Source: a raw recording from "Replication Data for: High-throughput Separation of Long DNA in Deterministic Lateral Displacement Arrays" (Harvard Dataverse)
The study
The authors drive purified, dye-stained DNA of different lengths by pressure through PDMS micropillar arrays (deterministic lateral displacement). Sample enters along one side beside DNA-free buffer; objects that interact with the pillars may be shifted sideways towards the other side. They vary DNA length, concentration and pressure. There are no cells or enzymes.

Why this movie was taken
It is one recording in a pressure series on phage T4 DNA (166 kbp) at a lower (2.3 µg/mL, this movie) and a higher (23 µg/mL, low salt) concentration. Buffer here: 5x TE, 3% beta-mercaptoethanol, Pluronic; 22 C. Pressure 2000 mbar, mean gap speed about 18 mm/s. Pillar pitch about 18 µm, gaps 2.8 µm, row shift 1/50. View: array outlet, flow bottom to top (inferred). Grey is widefield fluorescence of YOYO-stained DNA; pillars are unstained. 10x, 1.6 µm/pixel, field about 820 µm. Excerpt of 220 frames, 101.7 ms apart, 3.76 to 26.05 s of a 30 s recording; when flow started is unknown. Exposure is 100 ms and DNA travels more than the field height per frame, so moving molecules are blurred and apparent motion can be aliased. Slight smoothing, fixed contrast, gamma 0.7.

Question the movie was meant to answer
Where across the outlet does dilute T4 DNA lie at this pressure, and how does its distribution behave over time?

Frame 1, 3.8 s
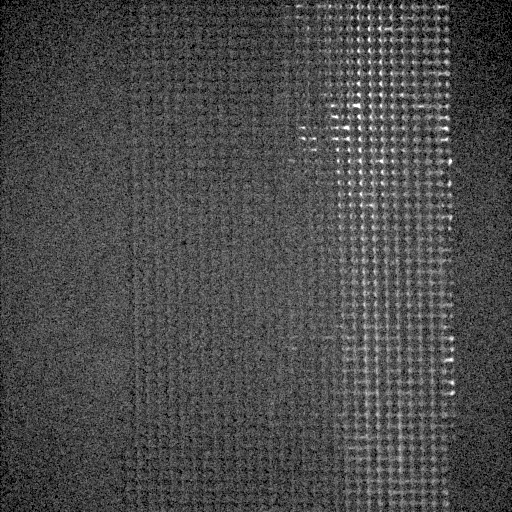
The system is a purified polymer in flow, with no cells: YOYO-stained T4 DNA, 166 kbp or roughly 56 µm of contour, pushed between micropillars. At rest such a molecule coils to a few micrometres, comparable to the 2.8 µm gaps. A rigid sphere larger than about 0.6 µm (the usual empirical estimate for this geometry) would be bumped sideways at each row, while smaller objects would follow the streamlines. DNA is soft, however, and at 18 mm/s shear probably stretches and deforms it, so the experiment asks whether dilute T4 still displaces and holds a steady lateral position.

Here the DNA occupies about the outer third of the pillar array, up to its outer wall, and the rest is nearly empty. Molecules move far within one exposure, so the lattice glow is the summed passage of many of them, brightest in the open spaces between pillars, where the channel widens and flow slows. The band's inner border is sharp upstream, but near the outlet it brightens and spreads inward. Bright spots there and along the wall probably mark DNA slowed, snagged or clumped at pillars, since freely moving molecules would smear. One frame cannot show whether they persist, nor which side the sample entered.

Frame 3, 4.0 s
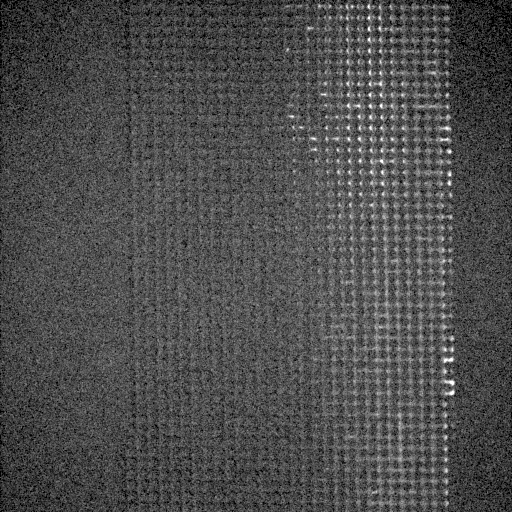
The DNA stream is not holding a fixed lateral position. Within 0.2 s its inner border has gone from sharp to more graded, with its half-brightness level about one pillar column further into the buffer side through the middle and upstream parts of the field; the first exposure is slightly darker everywhere, so its faint edge may be under-recorded. The bright patch on the inner flank near the outlet has broken into fewer, scattered spots lying further inward, so that DNA was at most briefly delayed there. A steady bump trajectory would keep the border in place; a fluctuating one suggests molecules differ in conformation or arrive unevenly, though two intervals cannot separate a trend from flicker.

Against the outer wall, DNA recurs at the same pillars: one site upstream stays bright throughout, while its neighbours fade and then return. This probably means molecules are retained or repeatedly caught in slow flow beside the wall, with some exchange, rather than permanently stuck.

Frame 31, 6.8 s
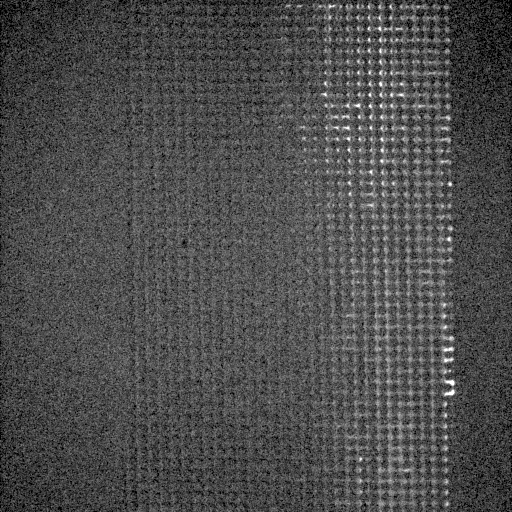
The dilute T4 stream wavers around a steady mean position rather than drifting. Over almost 3 s, many transit times, DNA stays in the same outer third of the array, while its inner border sharpens, then blurs by one to three pillar columns, and returns. The earlier broadening was therefore flicker, not the start of a trend. One object shows a separate path: at 4.4 and then 4.5 s it leaves a faint streak, first upstream and then onward to the outlet, in one lane about four columns beyond the border. It confirms the flow direction and stays in its lane across the whole field, as a bumped object would.

Near the outlet, DNA keeps reaching further into the buffer side over the same stretch of rows, and bright spots fade and reappear in some of the same spaces. This revises the idea of only a passing delay there: certain pillars probably catch or slow DNA repeatedly, then release it. Fouled or imperfect pillars could do this, as could slow pockets where stretched molecules linger; the frames cannot tell which.

At the outer wall, DNA still outlines the same upstream pillar, so a retained deposit is likely there, whereas wall spots nearer the outlet have dimmed, consistent with looser holding.

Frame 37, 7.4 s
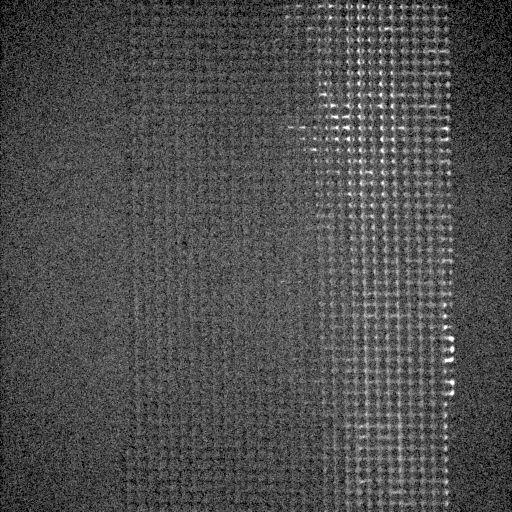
The dilute T4 stream keeps its lateral place, in the outer third of the array, while the way molecules are held up near the outlet becomes clearer. DNA reaches into the buffer side over the same few rows and lights a limited set of spaces there. Several bars on the inner flank are bright in most exposures, while spots further into the buffer side come and go every 0.1 s, often in the same or neighbouring spaces. Fixed sites with rapidly changing load probably mean slow pockets, or pillars that snag molecules for less than an exposure and let go; diverted local flow is also possible. Many of the spots are short bars running sideways between successive pillar rows. Flow there is expected to be slow, so DNA straying into these spaces, or draped between neighbouring pillars, would linger and shine. In a related square array with far more concentrated DNA, molecules collect in vortices between successive pillars and are shed in cycles [PMC10893274]; whether that happens here is not shown.

At the outer wall, DNA still marks the same upstream sites, with only their relative brightness changing, which supports retained material with partial exchange. No lasting sideways shift occurs.

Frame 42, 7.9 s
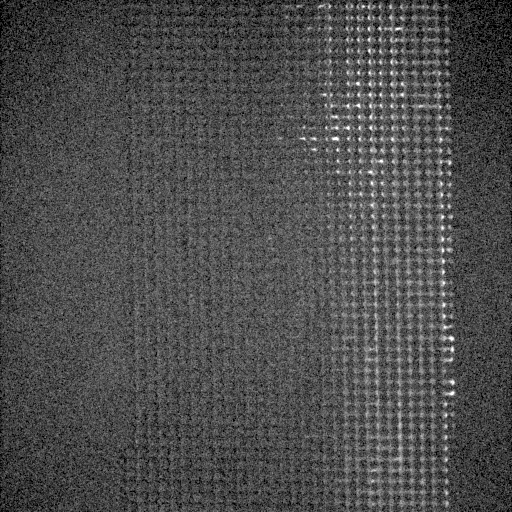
The dilute T4 stream stays in the outer third of the array, and the scale of its inward spread helps weigh mechanisms. With a row shift of 1/50, a fully bumped molecule would move only about one pillar column across the roughly 45 rows in view. Near the outlet, however, DNA again appears three or four columns beyond the upstream border, over the same few rows and in a shifting subset of the same spaces. Bumping within this view cannot carry DNA that far. Faint DNA already lies in the nearest two or three of these lanes upstream, though, so part of the spread may be molecules that arrive displaced and are slowed enough here to show; local cross-flow, or stretched molecules tangling with one another and with pillars, could supply the rest.

Along the outer wall, DNA lights up a run of consecutive spaces in the last lane, downstream of the retained material, which has itself dimmed while keeping its place. Some of that deposit may have been released and swept along the wall, but a passing clump from further upstream would look the same, and the dimming could be flicker.

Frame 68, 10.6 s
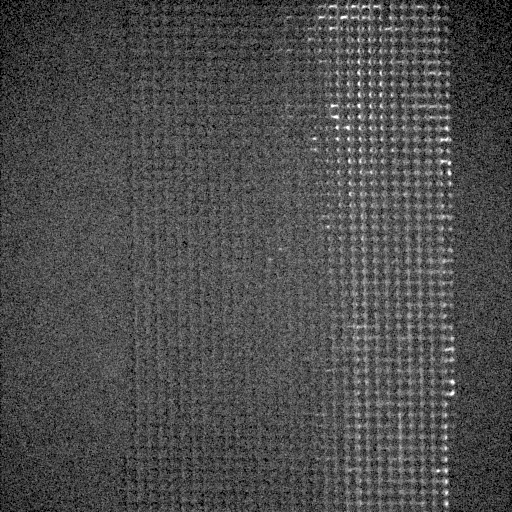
The last two pillar rows before the outlet change how they hold DNA. From about 8.9 to 9.2 s, strays three or four columns beyond the border fade from the last row, while sideways bars form within the inner part of the stream and remain to the end, raising the DNA signal in those lanes by roughly 40%. A lasting switch confined to a few rows, with the stream upstream unchanged, probably reflects an altered local flow path, such as material lodging or clearing at nearby pillars, rather than a change in DNA supply.

The T4 stream keeps its mean position over these 2.7 s. Upstream, its brightest lanes trade brightness from one exposure to the next without lasting change, so dilute DNA probably arrives unevenly, in clusters or strands, though chance variation in molecule number could contribute. Further upstream of the outlet rows, the inward spread weakens and returns over the same rows, and DNA recurs as bars between the same pillars well inside the stream, which favours fixed catching or slow-flow sites.

At the outer wall, the run of filled spaces has broken up, so it was transient. The deposit re-brightened in between, making its earlier dimming flicker; both its sites end somewhat faint, within the same range.

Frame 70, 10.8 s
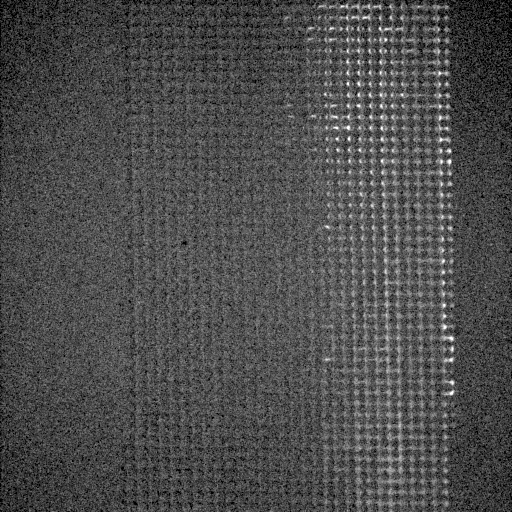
A burst of DNA appears to travel along the outer wall past the retained deposit. At first DNA fills consecutive spaces of the last lane upstream of it. A tenth of a second later both deposit sites flare well above their earlier brightness, and after another tenth the upstream spaces have emptied while a run downstream is bright. This order fits a clump moving along the wall lane at about 4 mm/s, slower than DNA inside the stream, so at most a brief delay at the deposit is needed, although separate clumps caught by slow sampling could look the same. The deposit has fallen back towards its earlier level with its outline intact, so most of the extra DNA was probably a passing load around a more firmly held core.

Within the stream, a short stretch of one upstream lane stays bright through all three exposures, at the same few rows as before, so it is more likely a fixed feature than delivery along the lane. A neighbouring inward lane now brightens further downstream, which would fit a passing strand. The stream's overall position is unchanged.

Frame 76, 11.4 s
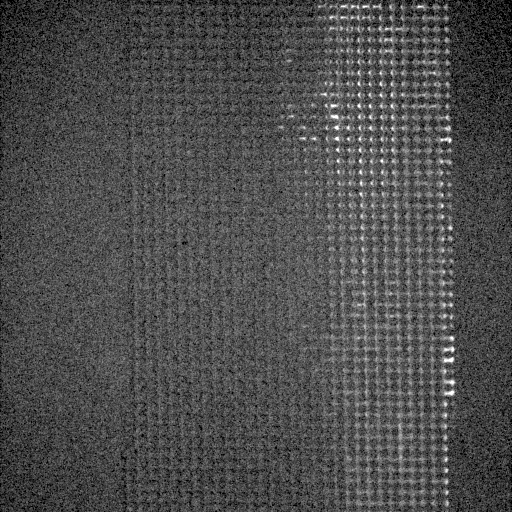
The outer-wall lane receives DNA in repeated pulses, and the retained deposit brightens as they pass. The deposit's downstream site brightens first, then the upstream one, then the downstream one again 0.1 s later; DNA then lights the last lane upstream in each of four successive exposures, and both sites weaken and flare again. Upstream brightening followed by downstream brightening is slower than passage between two sites only 60 µm apart should take, so DNA is probably slowed or briefly held at the deposit. At about 4 mm/s along the wall, 0.3 s would pass just over 1 mm of fluid, so this suggests a DNA-rich strand or a train of clumps rather than a single clump. Both sites are bright at the end, so release is not shown, but they are no brighter than in earlier flares.

The stream's inner border upstream shifts slightly toward the wall, within its earlier flicker. Near the outlet, DNA keeps straying inward over the same rows, in a changing subset of the same spaces, consistent with local slowing or snagging.

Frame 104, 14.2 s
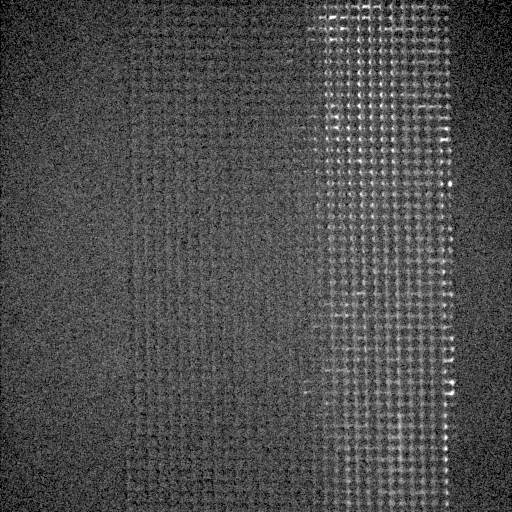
A single DNA object crosses the buffer side at 11.9 s, four to five pillar columns beyond the T4 stream, leaving a thin streak along one lane for about 0.6 mm within one exposure. It therefore moves at 6 mm/s or more, and over some 35 rows it keeps to a lane that leans away from the outer wall, as a bumped object would. The main stream stays in the outer third, so such displaced objects are rare exceptions.

The wall deposit keeps flaring and dimming from one exposure to the next without a sustained gain or loss, and both sites happen to be faint at the end, the downstream one more so. DNA reaches the last lane upstream in pulses throughout. This fits a firm core with a quickly changing passing load.

Near the outlet, molecules keep straying inward, and the spread is weakest now; brief, faint strays also appear beyond the border far upstream, so straying is not confined to the outlet zone. Sideways bars within the stream and one wall space near the outlet recur in most exposures. That favours repeated catching or slowing at a few sites, with strays more variable along the inner flank. Neither produces a lasting lateral shift.

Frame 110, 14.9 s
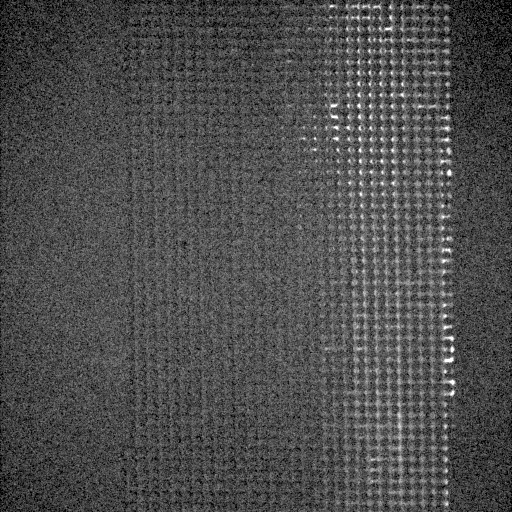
The retained wall deposit brightens again almost at once, while the free T4 stream wavers within its usual range. The downstream site is bright again 0.1 s after its dip, as passing DNA reloads or overlies it. DNA then brightens one more space at its downstream end and keeps recurring there, which suggests strands trailing from the core or a catch just behind it.

In the last two exposures the stream's inner border upstream lies about half a pillar column nearer the wall than average, no more than its ordinary flicker. Near the outlet, DNA still strays about four columns beyond the upstream border, at the usual sites, which favours local slowing, cross-flow or snagging there. One short upstream stretch of a lane stays bright throughout between the same rows, which points to a fixed feature, such as held DNA, rather than sustained delivery along the lane. By contrast, a compact spot on the inner flank upstream lasts a single exposure, probably a clump briefly caught, since free motion would smear it.

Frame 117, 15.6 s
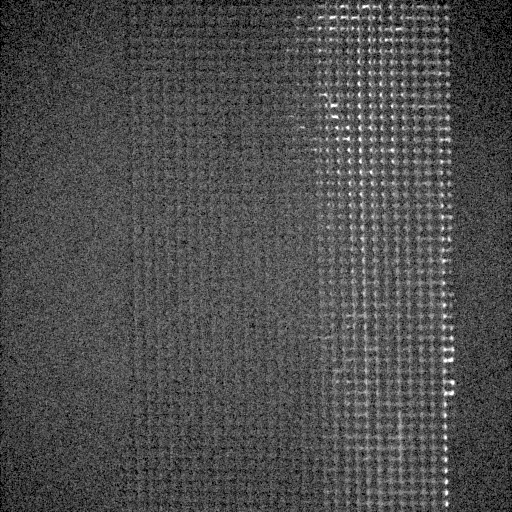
The T4 stream returns to its usual border: within 0.1 s the half-brightness level moves back about one pillar column on the buffer side, and it wavers there while the outer-third position holds. Near the outlet, strays keep appearing at a changing subset of sites; faint sideways streaks also appear for single exposures on the upstream inner flank, supporting my view that straying is not confined to the outlet.

At the outer wall, DNA reaches the last lane upstream in uneven pulses, strongest at the end, yet the retained deposit does not simply brighten with them. Its two sites dip and recover, sometimes separately, and finish about as loaded as before. Capture and shear loss are probably near balance, or these sites are nearly full.

One upstream lane stays brightest over the same five rows or so, 80–95 µm long, in every exposure. Passing strands would light a longer, changing stretch, so DNA held at one end and drawn out by flow may contribute. That length exceeds one T4 molecule, about 56 µm, or 76 µm if saturated with dye [PMC3799460 gives a 36% increase], so overlapping molecules, other stuck material or a local flow effect would be needed.

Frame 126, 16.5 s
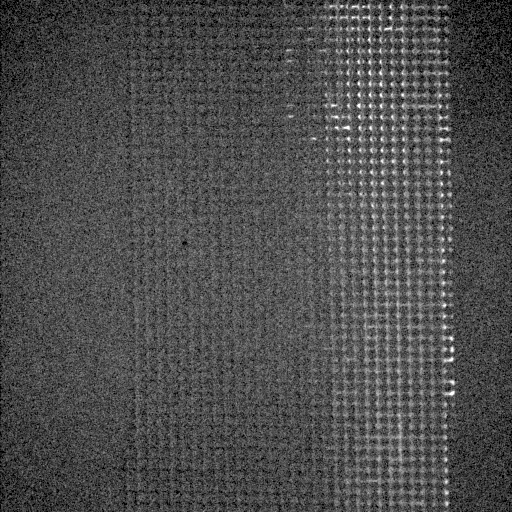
A single DNA object reveals its own path, well outside the main T4 stream. At 16.3 s it enters from upstream, leaving one thin streak about four pillar columns beyond the inner border, and at 16.4 s the streak resumes at the same row and runs some 0.6 mm to the outlet; none is present at 16.2 or 16.5 s. The bright end between the two therefore marks where the object was when one exposure ended and the next began, not release from a pillar. It travels with the flow at 6 mm/s or more. The two streaks together keep to one lane, leaning away from the outer wall, over nearly all 46 rows in view. A zigzagging object should change lanes about once in that distance, so this one was probably being bumped. A clump is more likely than one molecule, since it stays visible despite smearing.

DNA spots near the outlet recur in or next to this lane, so some strays probably arrive already displaced upstream. Bars on the inner flank persist at nearly the same pillars, supporting catching there too.

The short bright stretch of one upstream lane persists with ordinary flicker. The stream and wall deposit otherwise vary within their earlier range.

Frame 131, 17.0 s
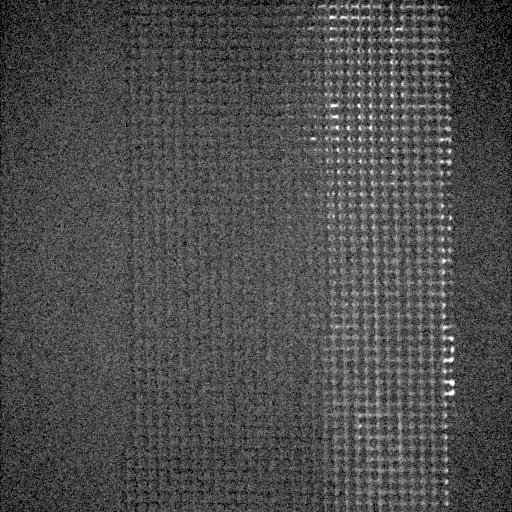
The T4 stream holds its outer-third position for another half second, but DNA keeps returning to particular spaces between pillars. On the inner flank near the outlet, one stray spot recurs in most exposures in the same row, shifting by about one pillar column. A wall space at the same level also recurs with brief dimming. This supports repeated catching alongside changing strays, while the faint spots in the lane of the earlier streak weaken.

Upstream, DNA or other stuck material still marks the same short stretch of one lane. At the end, DNA also forms sideways bars across several lanes beside it, possibly strands draped around pillars, although one exposure cannot exclude cross-flow or overlapping clumps.

The wall deposit fluctuates, then finishes brighter, with its downstream end again extended by a space. That fits passing or trailing strands, but is too brief to show net growth.

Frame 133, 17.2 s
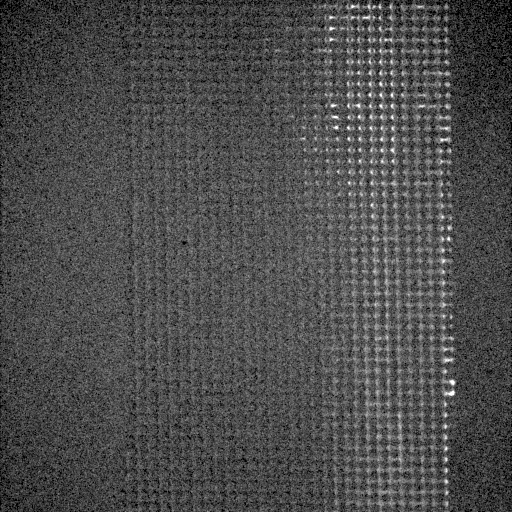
The T4 stream redistributes DNA among its lanes without leaving the outer third of the array. By the end, DNA has thinned in the two or three innermost lanes and concentrates in about five lanes just outside them. A weak shoulder reaches roughly two columns further into the buffer side through the middle and downstream rows. The once-sharp border becomes graded, probably because a DNA-rich bundle and more widely scattered molecules are passing together; a single exposure cannot show that this lasts.

Near the outlet, DNA stays bright as bars at nearly the same inner-flank pillars although the lane around them has dimmed. Local retention explains this better than passing density alone, and the recurring wall gap at that level fits too.

Upstream, the sideways bars vanish within 0.1 s, so they were transient, whereas the short lane segment beside them persists, keeping tethering plausible. At the wall, the deposit's downstream site dims while its upstream core stays bright, again suggesting unequal holding, within earlier flicker.

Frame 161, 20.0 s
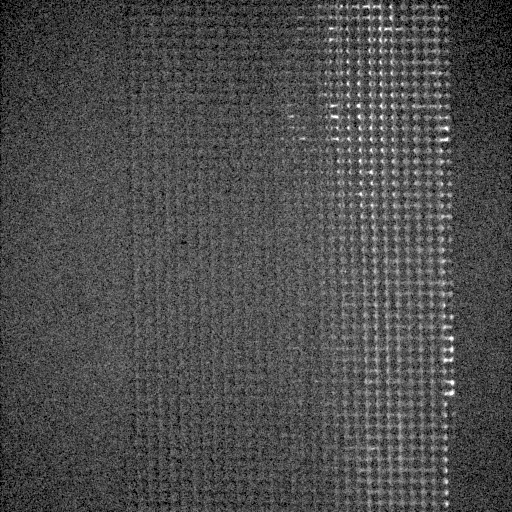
The dilute T4 stream keeps its outer-third position for almost 3 s more, and the thinning of its innermost lanes and the graded border do not develop into a trend: within half a second DNA gives a sharper border again, which then wavers as before.

Near the outlet, DNA holds bars at nearly the same inner-flank pillars throughout. Several columns further into the buffer side, strays disappear and return, often to the same space or its neighbours. A limited set of sites captures or slows DNA repeatedly, probably through snagging or slow pockets fixed by the local geometry. Their brightness in one exposure hardly predicts the next, so most molecules there are replaced within about 0.1 s.

At the wall, the deposit's downstream site reloads within half a second and stays bright across about three spaces, so its dimming was brief. Its upstream core also persists, consistent with a retained base exchanging DNA with the stream.

Upstream, the short bright lane segment stays in place between the same rows, slightly faint in the last exposure but within its usual flicker. A long-lived attachment or a fixed local feature explains this better than intermittent loading.

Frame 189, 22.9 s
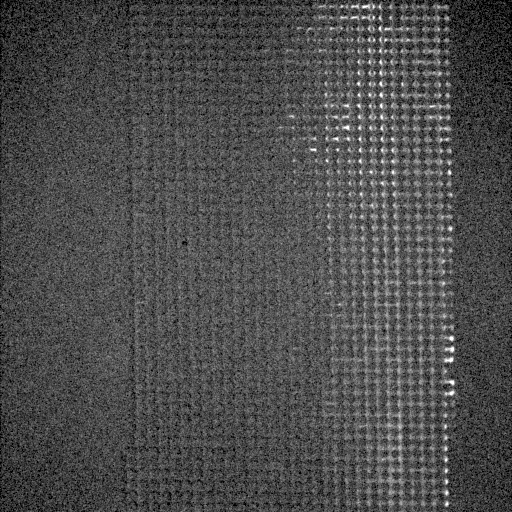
DNA wraps a pillar and stays there. From about 20.9 s a thin ring of DNA outlines one pillar a few rows before the outlet, about one column beyond the stream's inner border, and it is still present at the end, some 2 s later. Passing molecules would not mark a single outline so long, so one or more molecules are probably draped around the pillar: direct support for holding by snagging, not only by slow flow.

At 22.1 s another DNA object crosses the buffer side far from the stream, about 13 columns beyond its border and only some five lanes from the opposite wall. Its streak spans the field within one exposure, so it moves at 8 mm/s or more, and it keeps to one lane leaning away from the DNA-rich wall. Rare objects are therefore displaced across most of the array, while the dilute T4 stream itself shows no net shift in 3 s and its inner edge only flickers in sharpness.

Near the outlet, strays fade and then return to the same pair of spaces after about 2 s, though neighbouring inner-flank bars still shift by a space. At the outer wall, the deposit's downstream site dims and recovers, and a brief run of bright spaces downstream of it occurs with both sites loaded, so passing DNA explains it as well as shedding.

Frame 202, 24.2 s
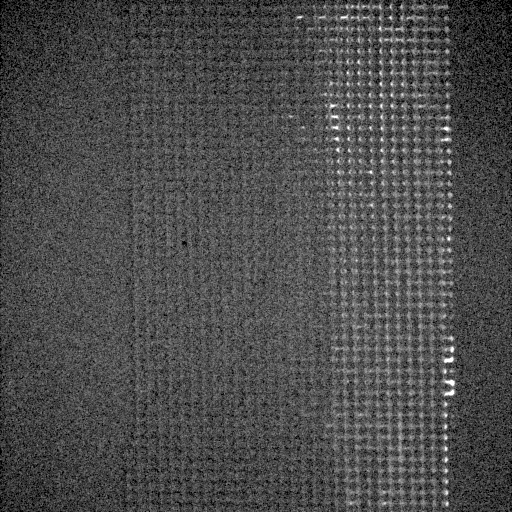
The DNA wrapped around a pillar near the outlet lets go. Its ring is still clear at 23.4 s and has gone by about 23.7 s, after almost 3 s in total, so a snagged molecule can be held far longer than transit and then released or broken by shear; the frames cannot tell which.

The T4 stream keeps its outer-third position for another 1.3 s. Upstream, its central lanes dim in the last exposure while the inner border lies near its usual lane, within ordinary flicker, probably from uneven delivery.

Near the outlet, DNA beyond that border weakens, but returns to the same buffer-side space even when faint. On the inner flank, bars keep forming along essentially one lane over about four consecutive rows, including when the strays dim. Capture or slow flow fixed by local geometry therefore fits better than density fluctuations alone. Wall spaces at that level also recur and end bright.

Both sites of the retained wall deposit stay loaded. A short run of bright spaces downstream of it appears once and is gone 0.2 s later, so it was passing DNA, whether shed or newly delivered.

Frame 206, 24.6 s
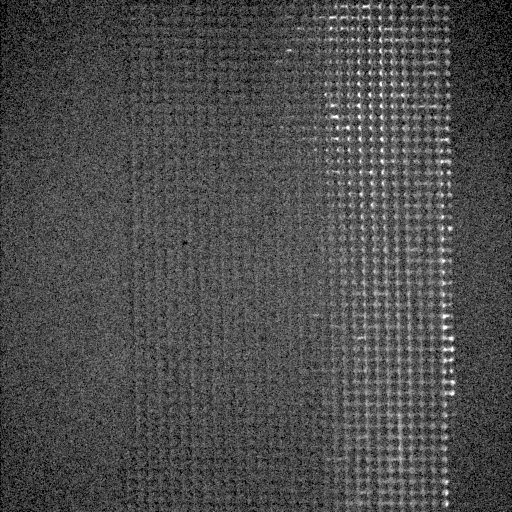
The T4 stream keeps its outer-third position, and its inner and central lanes look stronger over the outlet half of the field. These lanes were briefly below their usual level at the start, so the brightening by 24.4 s is mainly a return to it. The same lanes upstream stay smoother and dimmer, as they have throughout. Even delivery at constant speed would brighten a lane along its whole length, so molecules probably linger longer near the outlet, through slower flow or brief snagging; sharper focus there could exaggerate the contrast.

On the inner flank, the DNA bars fade at 24.3–24.4 s as the buffer-side strays strengthen, then return at nearly the same pillars as the strays weaken. DNA may be diverted between neighbouring sites, but one alternation could be chance.

At the outer wall, the deposit persists and its downstream end extends by about two spaces at the end, as DNA upstream of it thins. Shedding is possible, though similar runs have come and gone.

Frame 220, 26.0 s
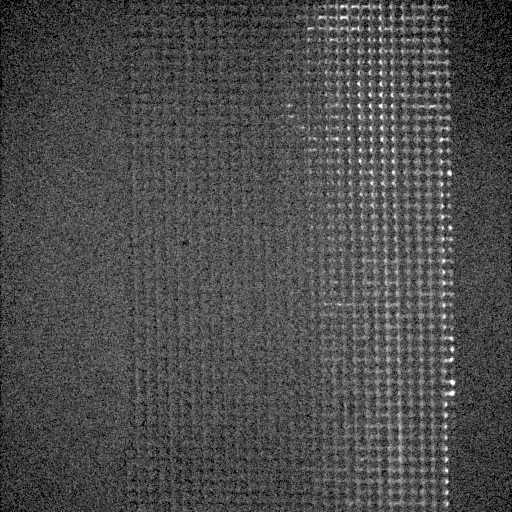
The dilute T4 stream ends the excerpt in the same outer third of the array, with only ordinary wavering of its inner edge. At 25.8 s DNA lights a thin line along one lane one to two columns beyond the border, bright through the middle rows and faint toward the outlet; at 25.9–26.0 s a weak shoulder fills the nearest buffer-side lanes upstream, while the middle rows are back at their usual level by the end. Probably a clump and then scattered molecules passed just outside the main stream; similar shoulders have come and gone.

Near the outlet, DNA bars on the inner flank are bright at 25.8 s and mostly gone by 26.0 s, so holding there is loose. Bars and buffer-side strays coexist at 25.3 and 25.8 s, so my suggestion that DNA is diverted from one to the other now looks unlikely.

At the wall, the deposit loses its downstream extension early, and its downstream site fluctuates and ends dimmer while the upstream core stays bright. Over 22 s, then, the T4 stream shows a stable mean position with continual fluctuation and local retention, without progressive sideways displacement.

